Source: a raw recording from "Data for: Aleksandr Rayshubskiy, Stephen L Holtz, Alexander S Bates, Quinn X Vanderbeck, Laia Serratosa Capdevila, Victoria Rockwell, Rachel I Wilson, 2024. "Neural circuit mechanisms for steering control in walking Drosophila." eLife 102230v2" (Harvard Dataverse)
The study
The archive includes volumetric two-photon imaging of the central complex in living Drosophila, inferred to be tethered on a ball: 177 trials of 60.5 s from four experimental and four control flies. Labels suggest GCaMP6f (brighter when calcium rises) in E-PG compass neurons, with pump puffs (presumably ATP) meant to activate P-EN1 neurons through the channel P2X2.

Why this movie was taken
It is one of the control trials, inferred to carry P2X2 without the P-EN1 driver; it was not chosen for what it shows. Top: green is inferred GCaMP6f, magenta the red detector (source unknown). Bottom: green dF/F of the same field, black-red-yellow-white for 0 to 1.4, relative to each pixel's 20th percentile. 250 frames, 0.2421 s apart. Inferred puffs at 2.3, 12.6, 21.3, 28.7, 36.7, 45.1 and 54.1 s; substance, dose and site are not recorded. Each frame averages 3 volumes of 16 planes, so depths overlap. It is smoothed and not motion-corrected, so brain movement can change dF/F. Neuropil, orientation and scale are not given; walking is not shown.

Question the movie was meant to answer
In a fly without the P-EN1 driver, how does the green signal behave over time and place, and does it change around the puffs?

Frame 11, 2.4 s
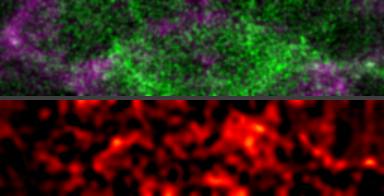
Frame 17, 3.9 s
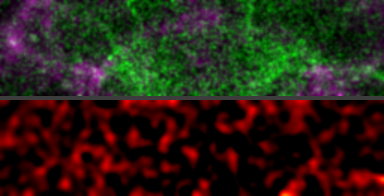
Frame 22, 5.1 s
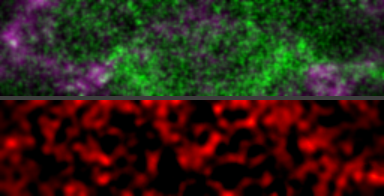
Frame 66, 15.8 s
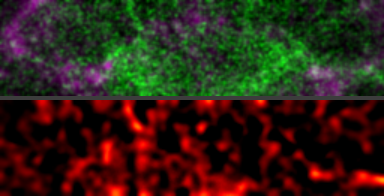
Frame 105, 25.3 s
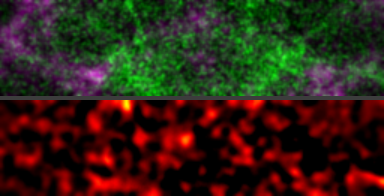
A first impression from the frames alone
Presumed E-PG neurites fire in a regular bout about every 5 s for the whole trial, independent of the puffs. Seen: the kymograph shows a weak bout near 1.7 s, then strong bouts near 6.6, 11.6, 17, 22.5, 28, 33, 39, 43, 49.5 and 54.5 s, with another starting at 60.5 s. Intervals are about 4.4 to 6.5 s, and even the weak first bout fits the series. Puffs are 7 to 10 s apart and fall before, during and after bouts. The earlier analysis found nearly the same bout times in another trial from this fly with different puff times. Known: E-PG activity follows heading and visual cues. Inference: something tied to the trial clock, such as a moving visual scene or commanded rotation, may carry a heading bump past this sector. Rhythmic turning by the fly, or an intrinsic network oscillation, is less likely but possible.

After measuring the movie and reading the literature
Fly compass activity returns every five seconds
In one tethered fly, a patch of presumed compass-cell activity flared at the same edge of the ring about every 5.3 seconds (11 flares in one minute-long recording and 11 in the other one opened), without following the chemical puffs; the cause is untested because walking was not available.

E-PG neurons carry a bump of activity around the ellipsoid body that follows heading. Here one sector at the lower edge of the field flares 11 times in a minute, with a 12th flare starting at the end. Intervals average 5.28 s, SD 0.47 s. Random bouts with a reasonable refractory time rarely come out so even, though the spectral peak alone does not beat correlated noise (p=0.06). The observation is confirmed.

The cause is not. Walking data were not available, so turning, the explanation I favour, is untested.

The flare is probably neural. Green roughly doubles locally while red structures beside the ring stay constant. Brain jerks run mainly near 0.6 Hz. Against this, motion with lags explains 31% of the signal in trial 19, above its null; in trial 15 it is not significant, and removing motion leaves the rhythm in both. Thirteen puffs fall at scattered phases, so tight pacing by puffs is excluded.

A second movie of the same fly repeats the place and pace: 11 bouts, 5.13 s. None of four movies from three other flies does, by one common measure. The claim therefore covers one fly, two movies of two.

The first reader preferred a trial clock. From about 17 s the two trials line up within 0.55 s over eight bouts, and a joint test gives p=0.019. But there are two trials only, the first three bouts differ by 0.8-1.7 s, the phase spread alone is unremarkable (p=0.37), and no display or commanded rotation appears in the Methods passages found. It is suggestive and unproven.

Does the bump travel? Sweeps are significant in 9 of 22 bouts, 6 rightward and 3 leftward; 4 of 22 curve in and out; 13 show no significant sweep. In the main movie 4 of 5 significant sweeps go the same way, so uneven circling is not excluded there; trial 19 splits two and two. The entry/exit test failed to decide, and the average pattern is mostly standing. Overlapping depths and the cropped edge could hide travel, so an intrinsic rhythm is also open.

My best reading, about 50%, is repeated turning in both directions that returns the bump to one sector. The nearest paper opened, the source itself (PMC12279373), says the control bump is often moving; I found no regular rhythm reported there. A published steering model oscillates at high gain (PMC10881397), which is a possible mechanism only. What is left as new is the steady 5 s return in one fly.

Deciding test: ball rotation and bout phase for all fly 01 trials. Rotation tied to each bout would make this ordinary compass tracking.

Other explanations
1. Trial-clock stimulus or rotating scene (first reader's preferred inference), about 15%. Needs many trials and a stimulus log; I had 2 trials and no log. For: from 16.9 s the bout centroids of the two trials differ by at most 0.55 s over 8 bouts; zero-lag correlation 0.65; all-bout matching p=0.048; joint phase test p=0.019; interval correlation 0.63 (p=0.06). Against: first three bouts 1.7, 1.3 and 0.8 s apart; phase spread alone p=0.37; no visual display or commanded rotation in the Methods passages found; no shared phase in 0 of 4 movies of other flies (max |r| 0.19-0.32).
2. Intrinsic network or arousal oscillation without turning, about 15%. For: regular, mostly standing pattern, no significant sweep in 13 of 22 bouts. Against: the clear sweeps. Not excluded.
3. Uneven or steady one-way circling, about 13%. For: low interval CV; 4 of 5 significant sweeps in trial 15 go one way. Against: 2 and 2 in trial 19.
4. Brain movement or rig artefact, about 5%. For: lagged motion explains 31% in trial 19, above its null. Against: not significant in trial 15; stable red structures; rhythm survives regression. The co-variation may be behaviour-linked (inference). Axial motion is tested only indirectly.
5. ATP puffs, under 2%: scattered phase.

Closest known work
Nearest: PMC12279373 (opened, passages): same dataset; spontaneous bump motion in controls noted. What is left as new is only the regular 5 s return in one fly.
PMC5440168 (opened, passages): E-PG bump follows turns in darkness with slow drift; same signal, no steady roughly 5 s rhythm in the passages read.
PMC10881397 (opened, passages): its steering model "overshoots the goal and tends to oscillate" at high gain; a possible mechanism, a model result, not a measured bump rhythm.
PMC10881393 (opened, passages): EPG heading and goal steering; no regular rhythm in the passages read.
PMC8694699 (abstract only, not opened): grooming bouts alternate at 0.3-0.6 Hz; slow rhythm in flies, faster than this and not in compass cells.

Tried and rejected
Duplicate recording: frame-difference noise between trials 15 and 19 correlates at 0.013 and the motion traces differ, so they are separate. Motion phase-locking at harmonics 1-3: none significant. Late-bout matching p=0.001 is discarded because the window was chosen after seeing the data. One-way travelling wave: average phase map mostly standing. Entry/exit side: too noisy. Fly 01 phase in other flies: absent.
Could processing make it? The 20th-percentile baseline and colour scale exaggerate flare size but cannot set times, since undoing them leaves the rhythm. Averaging 3 volumes and 16 planes overlaps depths and, with the cropped lower edge, can make a travelling bump look like a standing flare and hide it between bouts. Fast activity could in principle alias, but flares lasting 1-2 s, confined to one sector, with some sweeps, make this unlikely (inference; raw volumes not available).

